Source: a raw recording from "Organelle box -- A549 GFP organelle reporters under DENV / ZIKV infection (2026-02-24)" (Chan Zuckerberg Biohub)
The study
Live A549 human lung adenocarcinoma cells, each well carrying one GFP-tagged organelle marker, were imaged in 3D every 6 h on a spinning-disk confocal in two uninfected wells, a Dengue-infected well and a Zika-infected well. The collection allows organelles to be compared across these conditions.

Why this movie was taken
It is one uninfected control field, from well B2; this marker has 17 control fields (wells A2, B2), 9 Dengue (C2) and 9 Zika (D2). Nobody selected it for what it shows. Two grey panels show the same field. Left: GFP-tagged TOMM70, marking the mitochondrial outer membrane, as a maximum projection that may not span the cells' whole depth, reduced in size, gamma 0.7, fixed contrast; the brightest parts can saturate. Right: label-free phase, one plane. There is no nuclear, membrane or infection channel. Scale 0.352 µm per pixel. Only 4 frames, at 0, 6, 12 and 18 h after the first, so cells can move, divide or detach unseen between frames. Bleaching, drift and focus are uncorrected. Fields of one well may overlap and are not independent replicates.

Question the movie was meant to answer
Without virus, what do the mitochondrial network and the cells look like over 18 h, and does either change?

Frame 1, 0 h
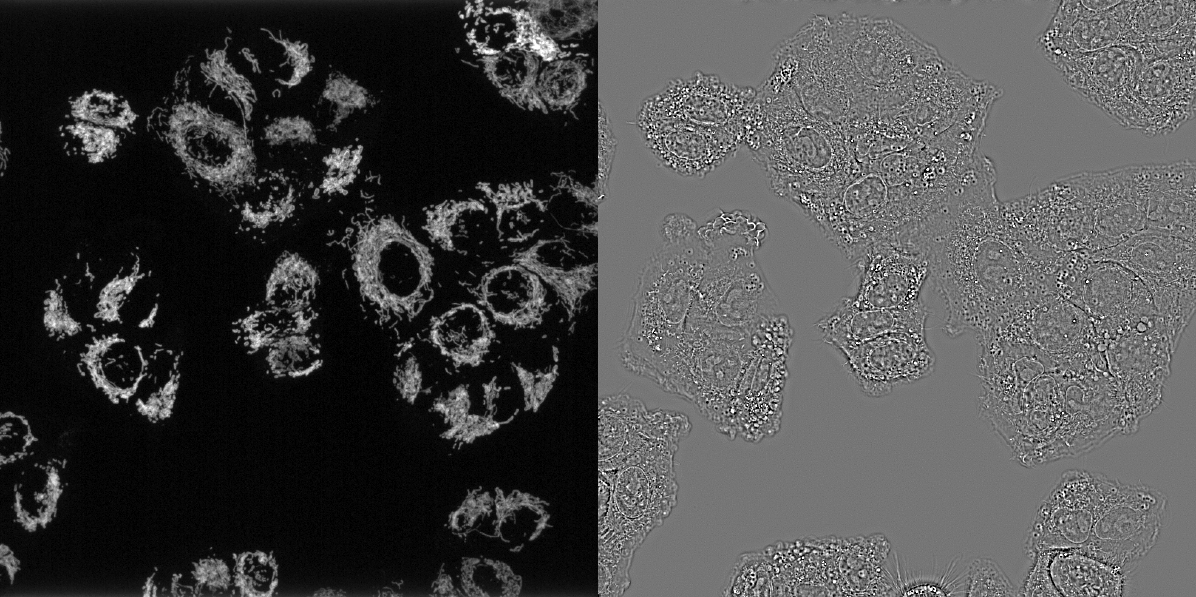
These A549 cells grow as an adherent epithelium, and each carries a mitochondrial network outlined here by TOMM70. This outer-membrane receptor takes up chaperone-delivered precursor proteins, such as metabolite carriers, and hands them to the TOM import pore. In other work it also binds MAVS-pathway signalling partners, one reason to map it before asking what Dengue or Zika does. Fusion by mitofusins and OPA1, fission by DRP1, and transport along microtubules normally set the network's shape; this control asks how far it drifts without virus.

At the start the cells sit in separate islands with open substrate between them, so they have room to spread and divide. Most mitochondria crowd around the nuclei, forming rings or one-sided caps, while the thin peripheral lamellae seen in phase hold few. Cells differ: the large, spread cell at the edge of the biggest island has long filaments radiating outward, whereas neighbours in smaller clusters hold denser, shorter rods. That probably reflects cell thickness and cycle stage as well as the fusion–fission balance, and overlap in projection can hide connections. One cell at the lower border is rounded with radiating retraction fibres, probably entering mitosis, though detachment would look similar. Blebs edge one left-hand island, but most cells look well attached.

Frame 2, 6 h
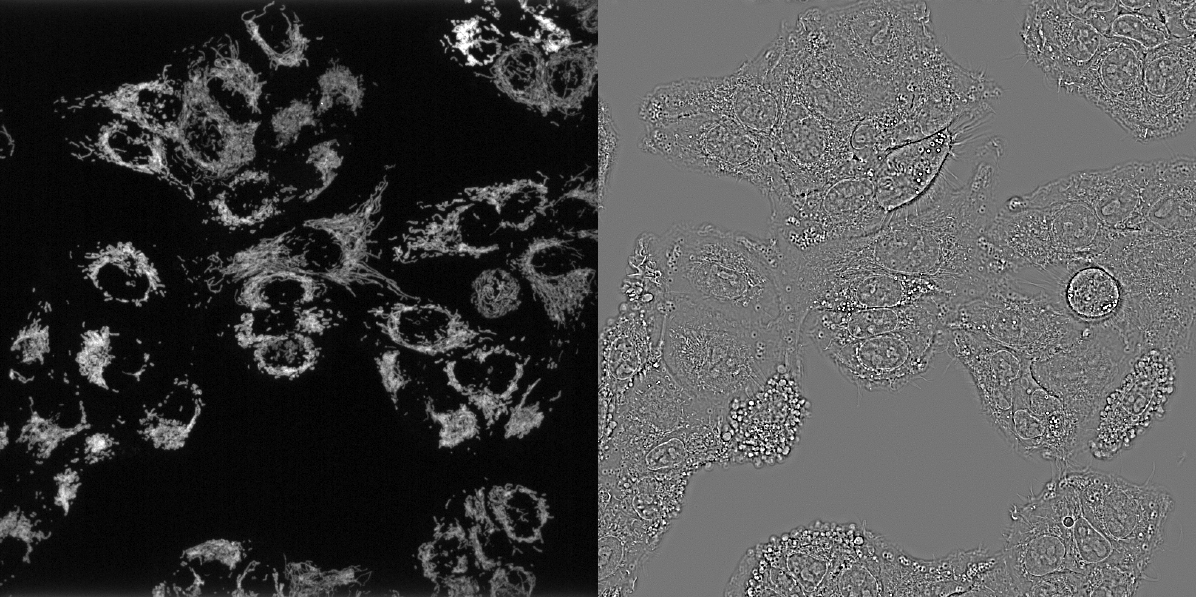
The cells are spreading and migrating, and their mitochondria are redistributed with them. The large spread cell beside the biggest island, if tracked correctly across 6 h, has carried its nucleus roughly 30 µm to lie against the small central cluster. Its TOMM70-labelled ring has become long, near-parallel filaments running into its extensions, probably along microtubules reoriented as it elongated. The compact pair at upper left has flattened against the top island, and its mitochondria now reach into the new lamellae. This favours cell shape as one source of the earlier differences between cells.

Within the right-hand island, a cell that probably had a perinuclear ring at 0 h is now a smooth sphere filled with short, curled mitochondrial threads, suggesting mitosis; in other cells, CDK1-activated DRP1 fragments the network at this stage (PMC8595210). The rounded cell at the lower border is gone, with flat cells there now, but its division went unseen. At the open edge of the top island a thick, vacuole-bearing cell is pulling in, with retraction fibres left on the substrate; it may be retracting or starting to round. Two cells at island edges are heavily blebbed, possibly stressed, yet nearby cells keep filamentous networks without field-wide fragmentation.

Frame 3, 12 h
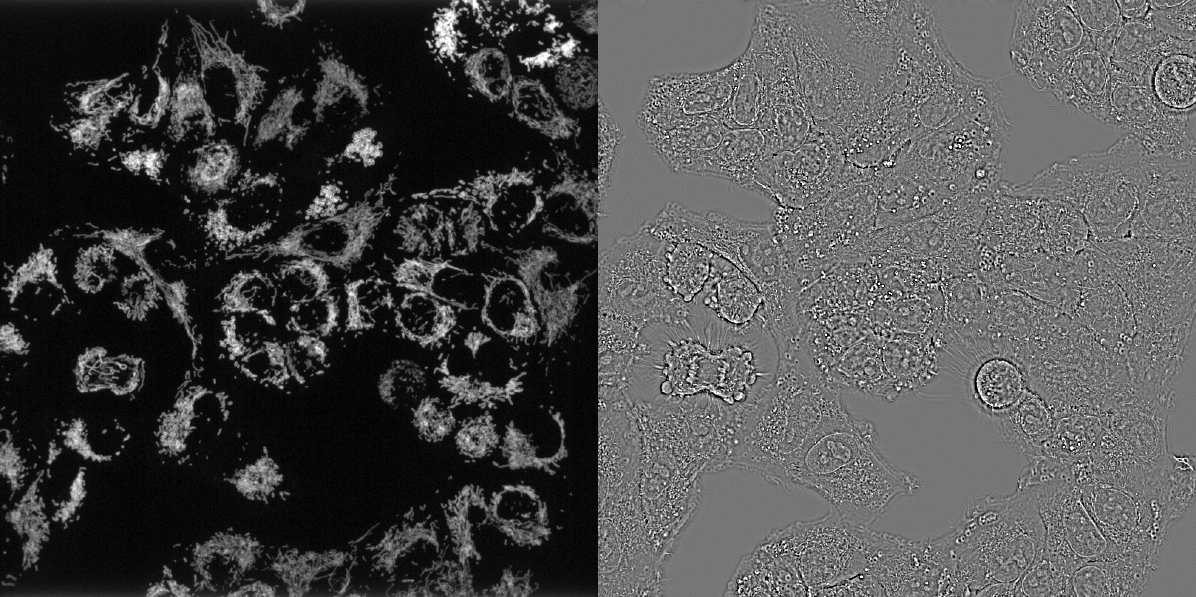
The epithelium is proliferating, and its cells pass mitochondria to their daughters. In the left-hand island, one cell is caught as cytokinesis begins: its furrow is still shallow, blebs at the poles probably vent cortical pressure, and two transverse bands about 10 µm apart are probably the separated chromosome sets. Its TOMM70-labelled mitochondria occupy both halves, with tubules up to about 10 µm long crossing between them. In other cells mitochondria are still fragmented in anaphase and lengthen during telophase and cytokinesis (PMC8595210), so here the network either broke up only partly or re-fused early. Just above, two rounded, blebbed cells face each other across a narrow cleft and carry similar partial rings of short mitochondria, very probably daughters of a division just completed.

The earlier sphere in the right-hand island is gone, and two rounded cells now sit elsewhere, probably newly mitotic. The central cluster also appears to hold more cells, and the islands are merging as they spread. Neither strongly blebbed cell remains recognisable; they may have flattened, divided or detached, so stress is less certain. In the top island, near where the thick cell was retracting, two neighbouring cells with vacuoles hold clusters of swollen, ring-like mitochondria roughly 2 µm across. Such rings are linked to stress elsewhere (PMC12377718), but filamentous networks persist in the cells around them.

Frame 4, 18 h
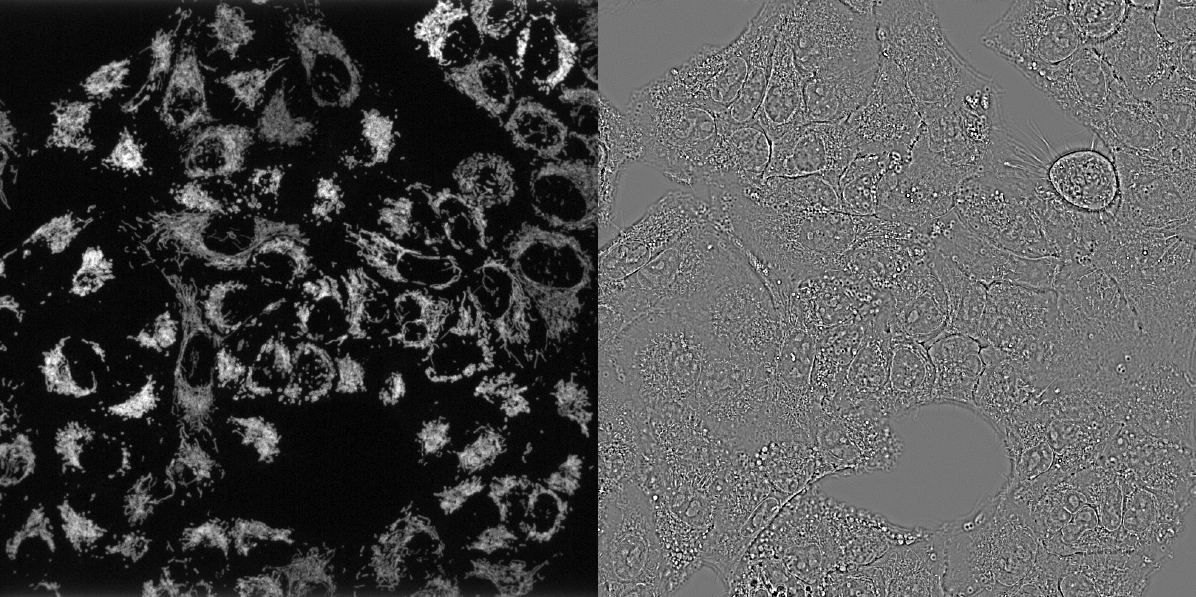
The epithelium is closing into a near-continuous sheet: cells now cover about nine-tenths of the field, leaving a large gap bordered by flat lamellae and smaller openings at its edges. The dividing cell is gone from the left-hand island. Two flat, adjoining cells near its former position, probably its daughters, now hold dense TOMM70-labelled caps beside their nuclei, suggesting that the inherited tubules gathered around each nucleus as the cells re-spread.

Both rounded cells of 12 h are no longer round at their former sites. A new one with retraction fibres stands at the upper-right gap, and another is cut by the field's edge in the upper-right island, so cells are still entering division. Short rods and threads fill the first, so if it is mitotic, its network is not fully broken up. In the left half, elongated cells keep long filaments aligned with their axis, again linking network form to cell shape. Crowding explains less: the compact caps occur in tightly packed cells but also in the broad, flat probable daughters, so time since division or expression level may matter too.

Over 18 h without virus, individual networks were remodelled by spreading and division, but I see no field-wide fragmentation or collapse.

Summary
These A549 cells spread, migrate and divide, and their TOMM70-labelled mitochondria are rearranged as they do so. Fusion, fission and microtubule transport are known to set network form, but none is measured here.

At 0 h, cells occupied separate islands, with mitochondria in rings or one-sided caps around nuclei and few in the thin lamellae. By 6 h, spreading cells carried mitochondria into new extensions. If tracking is right, the large spread cell moved about 30 µm and its ring became long, near-parallel filaments. One cell had rounded into a mitochondria-filled sphere, probably in mitosis. At 12 h, a cell beginning cytokinesis held long tubules in both halves, a rounded pair beside it had very probably just divided, and merging islands closed the gaps. By 18 h the cells formed a near-continuous sheet with a few openings. Elongated cells kept aligned filaments, so cell shape probably helps set the network. Compact caps occurred both in packed cells and in broad, flat ones, so crowding alone does not explain them; thickness and overlap in projection also affect appearance.

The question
The movie answers partly. The cells clearly change: covered area rises from about 62% of the field at 0 h to 71, 82 and 89%, and the nuclei I can make out rise from about 40 to about 70, helped by division (two divisions are caught at 12 h) and perhaps by immigration. Three other control fields, in both wells, also filled in. The mitochondria rearrange within individual cells (0 to 6 h, 12 to 18 h), but TOMM70 signal per covered area stays within about 6% of its starting value, so there is no sign of field-wide loss of the marker. Compact perinuclear networks look commoner at 18 h, but that is an impression by eye; long filaments persist and I see no general fragmentation or collapse. Six-hour gaps prevent secure lineages and rates, and one field cannot represent both control wells. Morphology also says nothing about membrane potential or respiration.

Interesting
1. The 12 h dividing cell keeps tubules up to about 10 µm long while its furrow is still shallow, and the probable mitotic cell at 18 h contains short rods and threads. Elsewhere mitochondria remain fragmented through anaphase (PMC8595210), so mitotic fission may be incomplete or quickly reversed in these cells. I am fairly sure of the tubules but not of their history. Minute-scale 3D imaging with a chromatin marker, with and without DRP1 inhibition, would test this.

2. The upper-right island holds cells with much stronger TOMM70 signal and clumpier mitochondria than their neighbours: one, perhaps two, at 0 h and two from 6 h on. Expression of the tagged protein may be inherited by daughters and might alter the network. The brightness difference is clear, but lineage is uncertain and saturation may exaggerate clumping. Sorting bright and dim cells and comparing total TOMM70 and network form would help.

3. Both rounded cells at 12 h look dim, and the one beside the lower gap shows less than half the signal of the 6 h sphere. It may express less tag, or may rise beyond the projected depth, which I favour weakly. Full-depth integrated intensity would decide, and would guard against misreading virus-induced rounding as marker loss.

4. Two uninfected cells at 12 h hold clusters of swollen, ring-like mitochondria about 2 µm across. Such shapes are linked to stress elsewhere (PMC12377718), so a few should be expected without virus; their frequency should be counted in all control fields before they are attributed to infection.

